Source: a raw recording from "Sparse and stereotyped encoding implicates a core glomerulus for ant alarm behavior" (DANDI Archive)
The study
The authors image odour-evoked calcium signals in the antennal lobe, the brain's first smell centre, of living clonal raider ants (Ooceraea biroi), using alarm pheromones, general odorants and a paraffin oil control. They ask how alarm pheromones are represented across glomeruli, and how alike this is between individuals.

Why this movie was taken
It is one of many recordings across ants and odours, not chosen for what it shows. A worker 97-104 days into adulthood (ObirOrco-QF2, 15xQUAS-GCaMP6s) received the alarm pheromone 4-methyl-3-heptanone (3%) from 2.3 to 7.3 s. GCaMP6s in olfactory sensory neuron axons brightens as calcium rises. Two-photon, right antennal lobe, up lateral, right anterior (may be rotated or mirrored). Left: fluorescence, fixed contrast, dim planes brightened. Right: largest dF/F among planes against the first two volumes, black 0% or less, white +196%; falls are hidden, and movement or depth drift can cause speckle, patches or bright edges. Maximum projection of 8 of 33 planes, 15 µm apart, 35-140 µm deep, so depth is lost and planes between are missing. Sideways movement was corrected per plane; bleaching was not. 40 volumes, about 1.2 s apart, 0-47.18 s; 0.385 µm per pixel.

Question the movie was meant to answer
Does fluorescence in the antennal lobe change around the odour pulse, and if so where, when and for how long?

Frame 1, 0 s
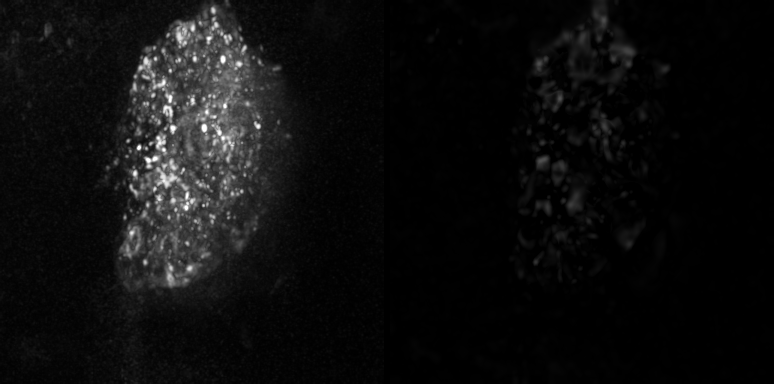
The antennal lobe is at rest, its olfactory sensory neurons not yet exposed to the alarm pheromone. These neurons have cell bodies in the antenna and send axons into the lobe, where, as known from other insects, axons carrying the same odorant receptor generally converge on one glomerulus, so an odour becomes a spatial pattern of active glomeruli. Clonal raider ants have about 500 glomeruli, reflecting a greatly expanded receptor family. Orco, the shared co-receptor, drives GCaMP6s here, so the signal comes from the sensory axons rather than from projection neurons or local interneurons. When odour opens the receptor channels, spikes reach the axon terminals, calcium enters and GCaMP6s brightens; the indicator's slow decay will outlast brief firing.

The labelled axons fill an elongated lobe with a dim neuropil studded with bright puncta, probably swollen terminals or indicator aggregates, so brightness alone does not mean activity. Faint rounded outlines suggest glomeruli, overlapped by the projection. The change map holds only weak, scattered patches; since this volume is half of its own baseline, these reflect noise, small movements or slight spontaneous fluctuation. The test is whether 4-methyl-3-heptanone recruits a few glomeruli or many.

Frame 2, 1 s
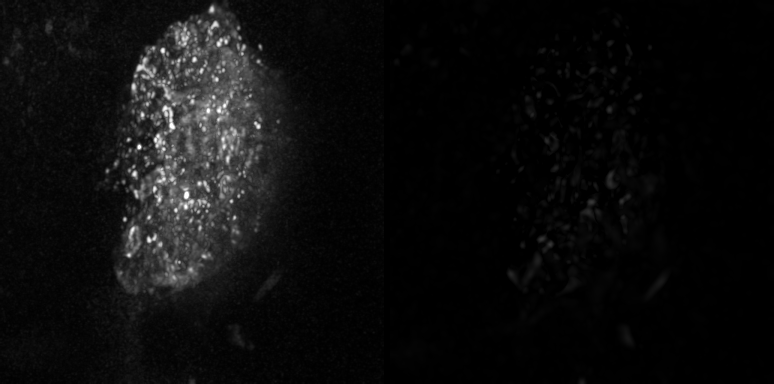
The sensory axons remain unstimulated, since 4-methyl-3-heptanone arrives only at 2.3 s, and no glomerulus-sized region brightens clearly. What changed is the tissue within the optical planes. Several bright puncta in the middle of the lobe vanish and others appear, while the looped bright structure near the lobe's edge and the lobe outline stay recognisable. Calcium is an unlikely cause, because GCaMP6s fades slowly and would not switch off so many separate spots within about a second. More probably the living brain shifted in depth, perhaps pushed by haemolymph pumping or muscle contraction, and sideways correction cannot undo that. Faint elongated structures outside the lobe appear in the same volume, which fits.

Movement therefore probably explains more of the earlier patches than noise or spontaneous firing. The baseline averages these two differing volumes, so a convincing odour response should fill whole glomeruli and persist across volumes, rather than show as isolated specks.

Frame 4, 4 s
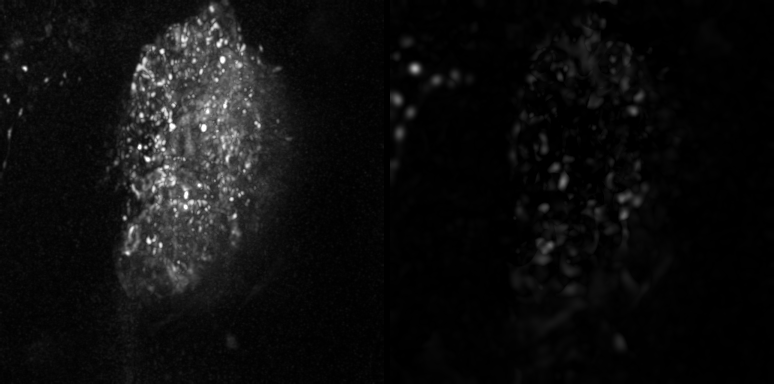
A varicose neurite outside the lobe gives the first rise of the trial, just over a second after the odour valve opened, while the sensory axons inside the lobe show no unambiguous response. Discrete beads along thin lines flanking the lobe's posterior side light up together between 2 and 4 s, in the fluorescence as well as in the change map. Depth movement could bring such beads into view, and an elongated structure beside the lobe's opposite edge does vanish in the same step. However, in two other recordings of this ant the same beads brighten just after odour onset, once with a different alarm pheromone, so a pulse-locked calcium transient is more likely. As the second odour also evokes it, the neurite is probably not selective for 4-methyl-3-heptanone; it may respond to both odours or to the airflow change, and its identity is unknown.

Within the lobe, a few compact patches in the middle strengthen after onset, and a faint diffuse one appears near the lateral end. These are candidates for odour-driven calcium entry into terminals, but the medial cluster was already faintly present before, so odour probably did not start it. No large-scale recruitment is evident yet.

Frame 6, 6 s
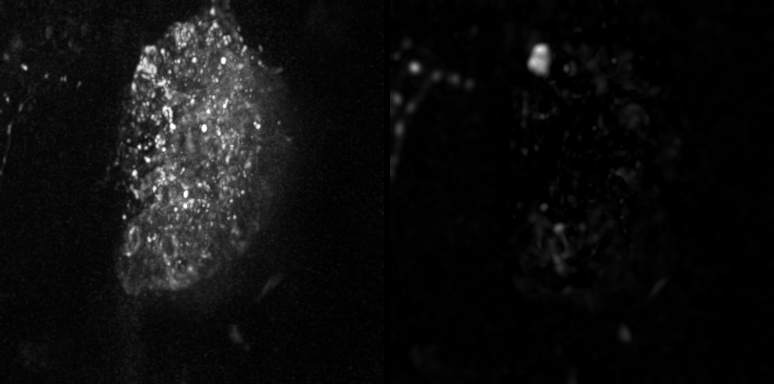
One compact region at the posterior-lateral edge of the lobe now gives the first convincing odour response among the lobe's sensory axons. It is absent at 4 s, lights up at its lateral end by 5 s, then fills medially by 6 s, when the lateral end eases slightly; the fluorescence rises in the same place. At roughly 9 by 12 µm it is the size of a glomerulus, so axons sharing a receptor sensitive to 4-methyl-3-heptanone are probably firing together and loading their terminals with calcium. A faint division within it could mean two adjoining glomeruli, or one sampled unevenly. The delay after 2.3 s probably combines odour travel with GCaMP6s rise time. Depth movement continues, but it fits poorly with one patch intensifying over two volumes while its neighbours stay dim.

The central candidates from 4 s have largely faded, so they were probably movement. The posterior beads stay in place and are about a fifth dimmer than at 4 s, as a calcium transient past its peak would be. Recruitment in the lobe looks sparse so far.

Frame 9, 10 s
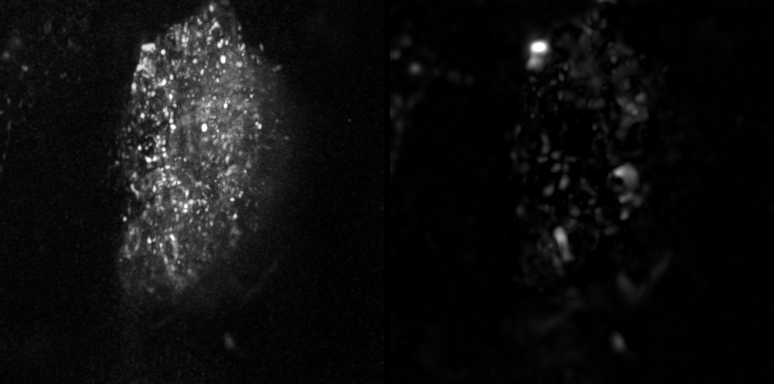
The posterior-lateral response outlasts the odour, which ended at 7.3 s. Its lateral part reaches the top of the scale at 7 s, dips at 8 s and is back at 10 s, so the sensory terminals probably still hold calcium, through continued firing, lingering odour or slow GCaMP6s decay. The adjoining medial part does the opposite, dimming at 7 s, recovering at 8 s and dimming again at 10 s. Such trading of brightness fits tissue sliding back and forth through the sampled plane better than two independent calcium signals, and favours two neighbouring glomeruli, or one unevenly sampled.

A second candidate appears on the anterior side: barely visible at 6 s, it strengthens through 8 s and persists at 10 s, glomerulus-sized. Its slower rise could reflect less sensitive receptors, but its notched edge leaves drift possible. A fainter, glomerulus-sized patch lateral to it rises over the same seconds and may be another.

The fine central speckle and rod-like medial structure look like movement. The posterior beads fade smoothly to less than half their 4 s brightness, keeping their pattern, as expected of GCaMP6s after a transient.

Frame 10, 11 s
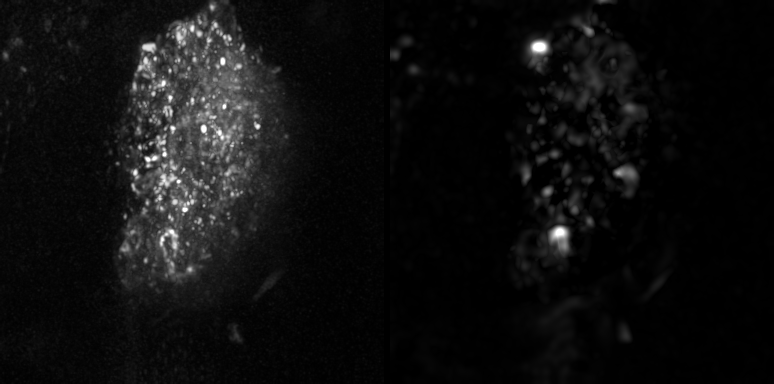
The posterior-lateral response persists about four seconds after the odour ended. Its lateral part stays at the top of the scale, so calcium in these sensory terminals has not visibly declined, although saturation would hide a modest fall. The adjoining medial part has almost gone, while its neighbour holds steady. This strengthens the case for separate compartments, but not for different calcium kinetics, because the tissue is still moving.

The anterior candidate keeps its place and notched outline while smaller patches medial to it disappear. That persistence makes a weaker, slower glomerular response more likely, though the notch still leaves drift possible.

The strongest new rise, in the medial lobe, is probably movement: the rod-like structure gives way to a broad cap as the looped structure there changes shape, and elongated structures outside the lobe shift too. Late calcium entry cannot be excluded. Faint diffuse signal spreads in the lateral-anterior lobe, but is too weak to call recruitment.

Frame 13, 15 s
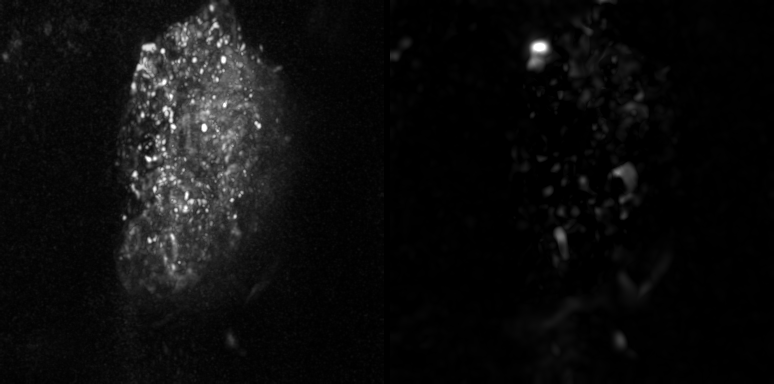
The posterior-lateral axon terminals stay brightly active almost eight seconds after the odour ended. Their lateral part still saturates the change scale, and the bright spot in the fluorescence holds its place. Passive GCaMP6s decay alone would usually have lowered the signal by now, unless the peak was far above the scale. Continued firing or lingering pheromone is therefore plausible, though a lasting shift that brings bright tissue into the plane could add to it. The medial part partly returns by 15 s, so its loss at 11 s was not a final calcium decline.

The anterior candidate is strongest at 12 s and has lost about half of its brightness by 15 s, while the fainter patch lateral to it also dims. A rise and fall over several seconds suits calcium entering and then clearing from sensory terminals. Speckle peaks at 12 s too, so movement probably exaggerates the maximum. The posterior beads have sunk close to their level before the odour.

The broad medial cap lasts through 13 s, then abruptly shrinks to a rod as speckle across the lobe drops and puncta rearrange. This supports movement rather than late recruitment. The diffuse lateral-anterior signal weakens too, so it remains unproven.

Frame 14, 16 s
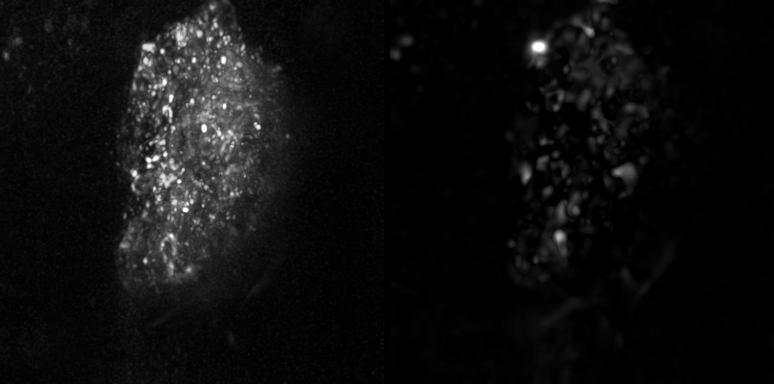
The lateral compartment of the posterior-lateral response still holds its signal almost nine seconds after the pheromone ended. Its core saturates the change scale and its fluorescence spot stays put, while puncta elsewhere in the lobe rearrange. Such stability suggests that these sensory terminals still carry raised calcium, although a lasting depth shift could contribute. The medial compartment dims again, repeating its earlier swings, so it is probably crossing the edge of a sampled plane rather than clearing calcium and reloading it within seconds.

The anterior candidate is about as bright as at 15 s, so its fall from the 12 s peak pauses; calcium clearing and movement are both still possible.

Speckle returns across the lobe, with the patch seen on its posterior edge at 11 to 13 s coming back, and a rounder medial spot. In the same step the medial loop becomes clearer and a bright body outside the lobe almost vanishes, so tissue movement explains these better than late glomerular recruitment. Faint lateral-anterior haze also strengthens, but remains ambiguous.

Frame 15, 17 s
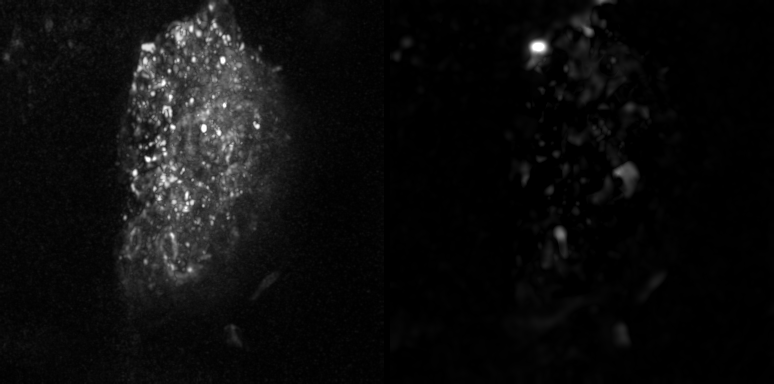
The lateral compartment of the posterior-lateral response is still at the top of the change scale almost ten seconds after the pheromone ended, while the tissue around it moves again. Its sensory terminals therefore probably still carry raised calcium, although saturation hides any moderate decline and a lasting depth shift could add to the signal. The adjoining medial compartment is now only a thin oblique streak, consistent with its earlier swings at the edge of a sampled plane.

The anterior candidate keeps its place and its brightness of 15 to 16 s as much of the central speckle fades, which supports a weaker glomerular response that is not made by the speckle. However, its notch sharpens and a faint crescent appears beside it, so displacement may still contribute.

The posterior-edge patch that returned at 16 s mostly fades within one volume. Meanwhile the elongated bodies outside the lobe reappear and the medial loop changes shape, so that patch was probably movement. No further glomerulus is convincingly recruited.

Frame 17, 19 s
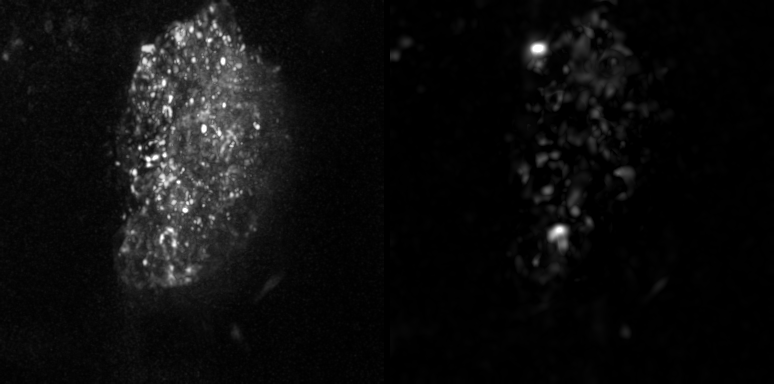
The lateral compartment of the posterior-lateral response keeps its signal more than eleven seconds after the pheromone ended. Its core still saturates the change scale through further tissue movement, so its sensory terminals probably still hold raised calcium, though a lasting depth shift could contribute. The medial compartment remains only weak fragments.

The anterior candidate drops to about half by 18 s and is a thinner hook by 19 s, about a quarter of its 12 s brightness. This continues a decline over several seconds, as calcium clearing would, but the abrupt step and uneven outline suggest that tissue leaving the sampled plane adds to it.

The medial cap returns abruptly by 18 s and persists. It has now come and gone without a new odour pulse, and by 19 s the loop there has become an arch while new puncta appear at the lobe's medial end. Movement therefore remains likelier than late or repeated firing. Speckle also rises across the lobe, so the slightly stronger lateral-anterior haze is not convincing recruitment.

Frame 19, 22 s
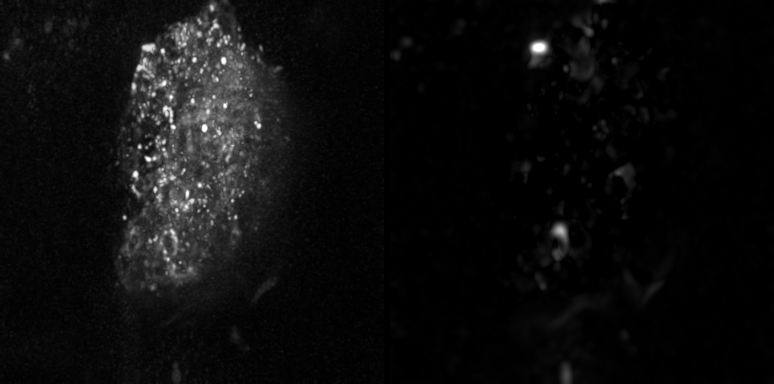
The lateral compartment of the posterior-lateral response still saturates the change scale about fifteen seconds after the pheromone ended. Its fluorescence spot stays fixed through another large tissue movement, which favours lasting calcium in these sensory terminals, through continued firing or lingering pheromone, over a chance shift, though a stable depth offset remains possible. The medial compartment is only a faint tail.

Most central speckle disappears by 22 s as several elongated structures emerge outside the lobe's medial end. So abrupt a loss fits tissue moving between sampled depths, not many axons clearing calcium together. The medial cap shrinks and then becomes an arch as the loop there closes into a ring, again tracking anatomy.

The anterior candidate is now a fainter, broken crescent, so slow calcium decay and drift remain inseparable. Part of the lateral-anterior haze, however, survives the speckle's loss as a glomerulus-sized oval. I dismissed that haze at 19 s; it is now a weak candidate for recruitment, but still unproven.

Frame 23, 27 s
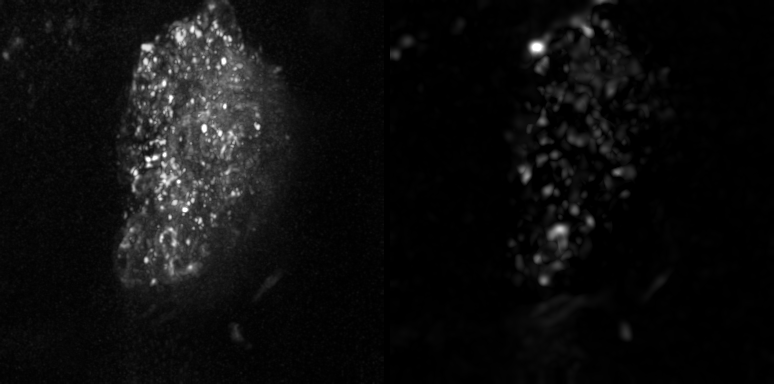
The lateral compartment of the posterior-lateral response still reaches the top of the change scale about twenty seconds after the pheromone ended, so its sensory terminals probably still hold raised calcium. Its saturated core is about a third smaller than at 10 s, a gradual shrinkage that began before this interval. The whole lobe has also dimmed by nearly a tenth, so bleaching may account for much of this, with little calcium yet cleared. Passive indicator decay alone looks increasingly unlikely to explain such persistence, leaving continued firing, lingering pheromone or a stable depth offset. The medial compartment flares at 24 s while the lateral one dips, fades at 25 s as the lateral one recovers, and returns as a detached patch by 27 s, repeating the earlier movement-like exchange between them.

Punctate rises build from 24 s and fill much of the lobe by 27 s. Most are smaller than the responding glomerulus, and they appear as bright puncta rearrange and a body outside the medial end disappears, so renewed depth drift is likelier than late recruitment. The anterior candidate shrinks to a small wedge, and the lateral-anterior oval dissolves into patchy haze, weakening my 22 s case for a glomerular response there.

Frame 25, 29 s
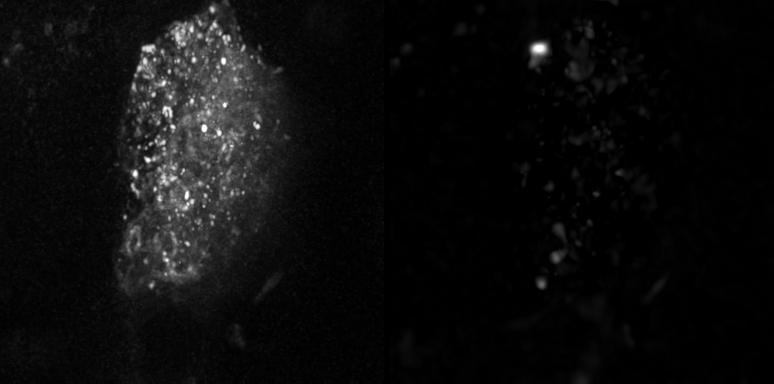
The lateral compartment of the posterior-lateral response still reaches the top of the change scale almost twenty-two seconds after the pheromone ended, even as most of the lobe falls back toward baseline at 29 s. If that fall means the tissue has returned near its baseline depth, a persistent depth offset becomes a weaker explanation, and lasting calcium in these sensory terminals, from continued firing or lingering pheromone, a stronger one. The core looks a little flatter at 29 s but does not regain its earlier size, and its saturated part is less than half that at 10 s. The slow fade therefore continues, through bleaching and perhaps the first calcium clearing.

Punctate rises thin slightly by 28 s, then mostly vanish within one volume as lobe puncta rearrange and a body outside the medial end fades, which fits movement. The medial patch breaks into a rod and spots in the same step.

The anterior candidate shrinks to a trace along with the speckle, so movement probably contributed to its late signal. The lateral-anterior oval stands out again as the speckle clears, partly restoring the weak case I made at 22 s.

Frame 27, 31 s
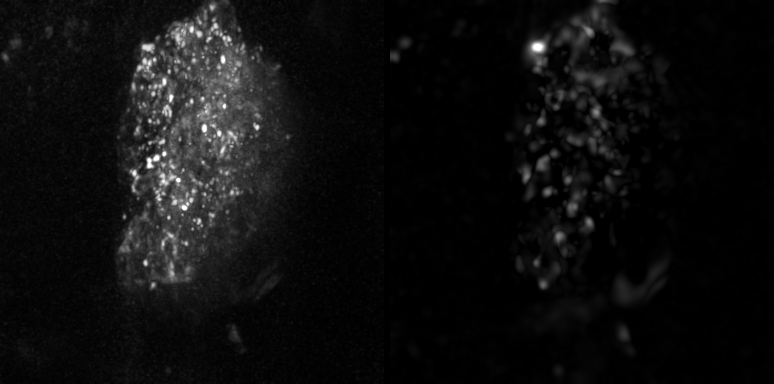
The lateral compartment of the posterior-lateral response still saturates the change scale almost twenty-four seconds after the pheromone ended, while the rest of the lobe departs from baseline again. Its core stays in place with only a slight change of outline, so the signal survives both quiet and displaced states of the tissue. That favours lasting calcium in these sensory terminals over movement, though a local depth offset is not excluded.

Elsewhere, small rises appear by 30 s and fill the lobe by 31 s. Bright puncta rearrange along the posterior side, and elongated bodies outside the lobe fade at 30 s, then return as a broader, striped form, so this looks like tissue shifting in depth rather than widespread axon firing.

The lateral-anterior oval loses its outline within a band curving around a dark centre, weakening its case as a responding glomerulus again. A wedge near the anterior candidate also returns with the speckle, so movement probably dominates its late signal.

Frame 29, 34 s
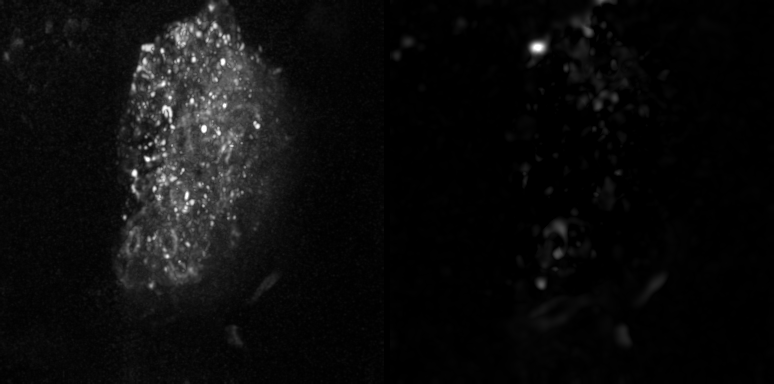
The lateral compartment of the posterior-lateral response still reaches the top of the change scale almost twenty-seven seconds after the pheromone ended, while rises across most of the lobe collapse by 34 s. This is the second such collapse it has outlasted since 27 s, so lasting calcium in these sensory terminals remains likelier than movement. Its saturated core is now only about a third of its 10 s size, and this slow fade slightly exceeds the general dimming of the lobe, so calcium may be starting to clear. Its dim surround also shrinks, probably because neighbouring tissue leaves the plane.

The speckle thins slightly by 33 s, then mostly vanishes within one volume as puncta rearrange and a medial arch returns around the loop. So many separate axons would be unlikely to clear GCaMP6s signal that fast together. Elongated bodies outside the lobe fade and then reappear, so the tissue is not fully back at its baseline depth.

The lateral-anterior band breaks into small fragments without restoring the oval, further weakening that candidate. Only a faint patch remains near the anterior candidate, too weak to call a response.

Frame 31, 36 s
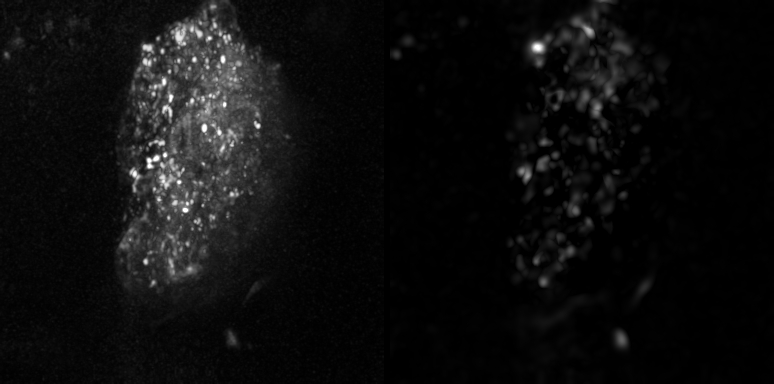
The lateral compartment of the posterior-lateral response still touches the top of the change scale about twenty-nine seconds after the pheromone ended, but it is now clearly weakening. Its saturated core holds at 35 s, then becomes smaller and rounder at 36 s, with a dim halo and a faint medial tail. The core has shrunk gradually since before 27 s without recovering, and by 36 s it fades faster than the lobe as a whole. Calcium is therefore probably clearing slowly from these sensory terminals, with movement adding small steps.

The quiet state was brief: scattered rises return by 35 s and fill the lobe by 36 s. Bright puncta crowd together along the posterior side, the medial loops lose their outlines and one elongated body outside the lobe fades. The lobe has now filled and cleared repeatedly, every several seconds and without new odour, which fits recurring tissue movement, perhaps muscle contraction, better than repeated axon firing. The lateral-anterior band strengthens with the speckle, so it still does not stand as a separate response.

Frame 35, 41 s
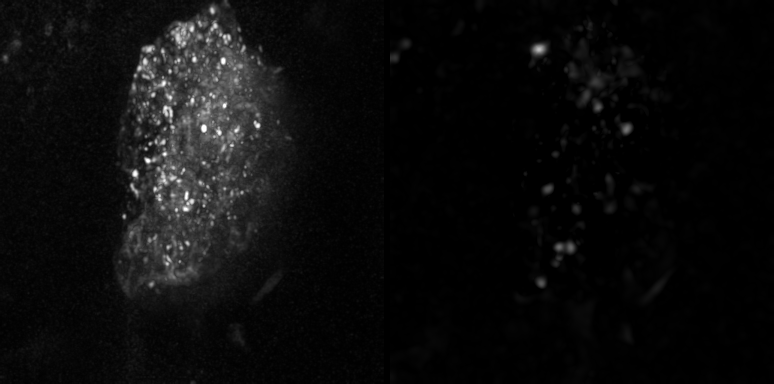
The lateral compartment of the posterior-lateral response remains the strongest rise in the lobe about thirty-four seconds after the pheromone ended, but its slow decline continues. Its core no longer saturates the change scale after about 38 s and loses about a fifth of its area between 36 and 40 s, beyond what the lobe's general dimming explains, so calcium is probably clearing from these sensory terminals. At 41 s it drops more sharply and flattens, with most of its halo gone. That step coincides with another lobe-wide collapse of speckle, so a changed slice through the glomerulus probably adds to it.

The lobe stays filled with small rises from 36 to 40 s, and its pattern at 40 s largely returns to that at 36 s. The rises then mostly vanish within one volume as posterior puncta rearrange, again fitting tissue moving between recurring positions. A small anterior spot appears at 40 s and remains, but it is too compact to suggest a glomerulus. Lateral-anterior haze survives in patches, without restoring the oval.

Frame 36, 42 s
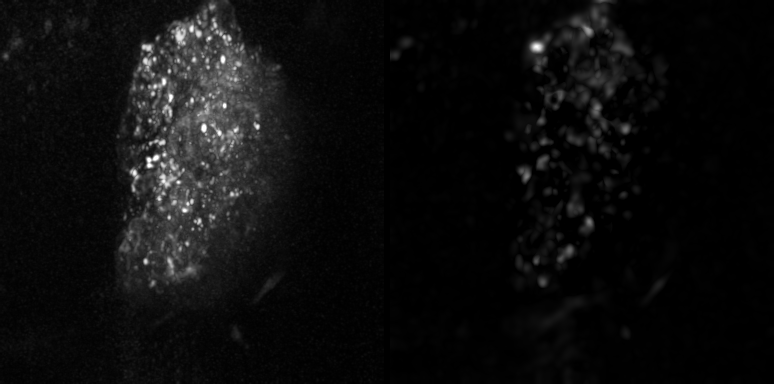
The lateral compartment of the posterior-lateral response recovers from its 41 s dip about thirty-five seconds after the pheromone ended. It reaches the top of the change scale only at a point, and its overall strength returns to that of 39 s rather than to earlier levels. The sharp dip was therefore mostly a changed slice through the glomerulus, while the slower decline beneath it stands. Its terminals probably still hold raised calcium, but the core now brightens as the tissue moves, so a depth offset could be adding to its apparent strength.

Small rises fill the lobe again in the same step, some as rings or paired blobs that look more like displaced puncta than whole glomeruli. Posterior puncta rearrange, the medial margin blurs and a faint elongated body appears beyond it, so this is probably another depth shift, not renewed odour-driven firing. Lateral-anterior haze strengthens along with the speckle and still forms no separate glomerulus, while the compact anterior spot persists slightly dimmer.

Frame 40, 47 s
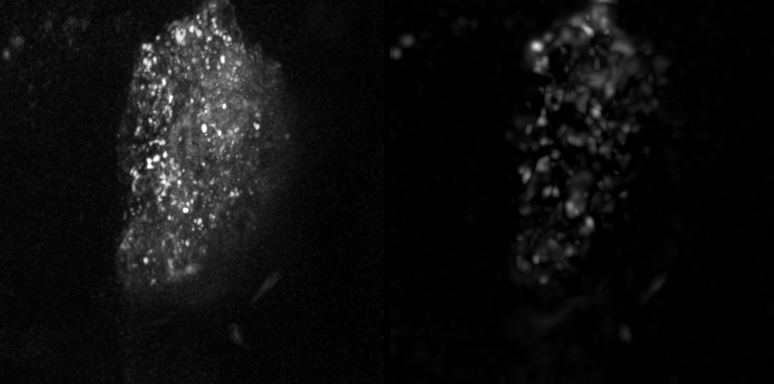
The lateral compartment of the posterior-lateral response is still the strongest rise in the lobe as recording ends, almost forty seconds after the pheromone stopped, but it has weakened substantially. Its core is smaller and dimmer again from 45 s, at about a third of its 10 s area, and its fluorescence rise has lost roughly two fifths after allowing for the lobe's general dimming. Calcium is therefore probably clearing slowly, though not gone. The medial compartment is a faint patch from 44 s and clearer at 47 s, again varying with the tissue.

The small rises now hold for several volumes, including the same ring beneath the response, while bodies outside the lobe come and go. The tissue has probably settled away from its baseline depth, so an offset may still add to what remains of the signal. Lateral-anterior haze broadens and strengthens, but with the speckle and without a glomerular outline.

Overall, the movie supports sparse recruitment: one strong, unusually persistent glomerulus-sized response, possibly with a neighbour; a weaker, shorter anterior one, perhaps with a companion; and a brief early rise in beads outside the lobe. The end of the persistent response was not recorded.

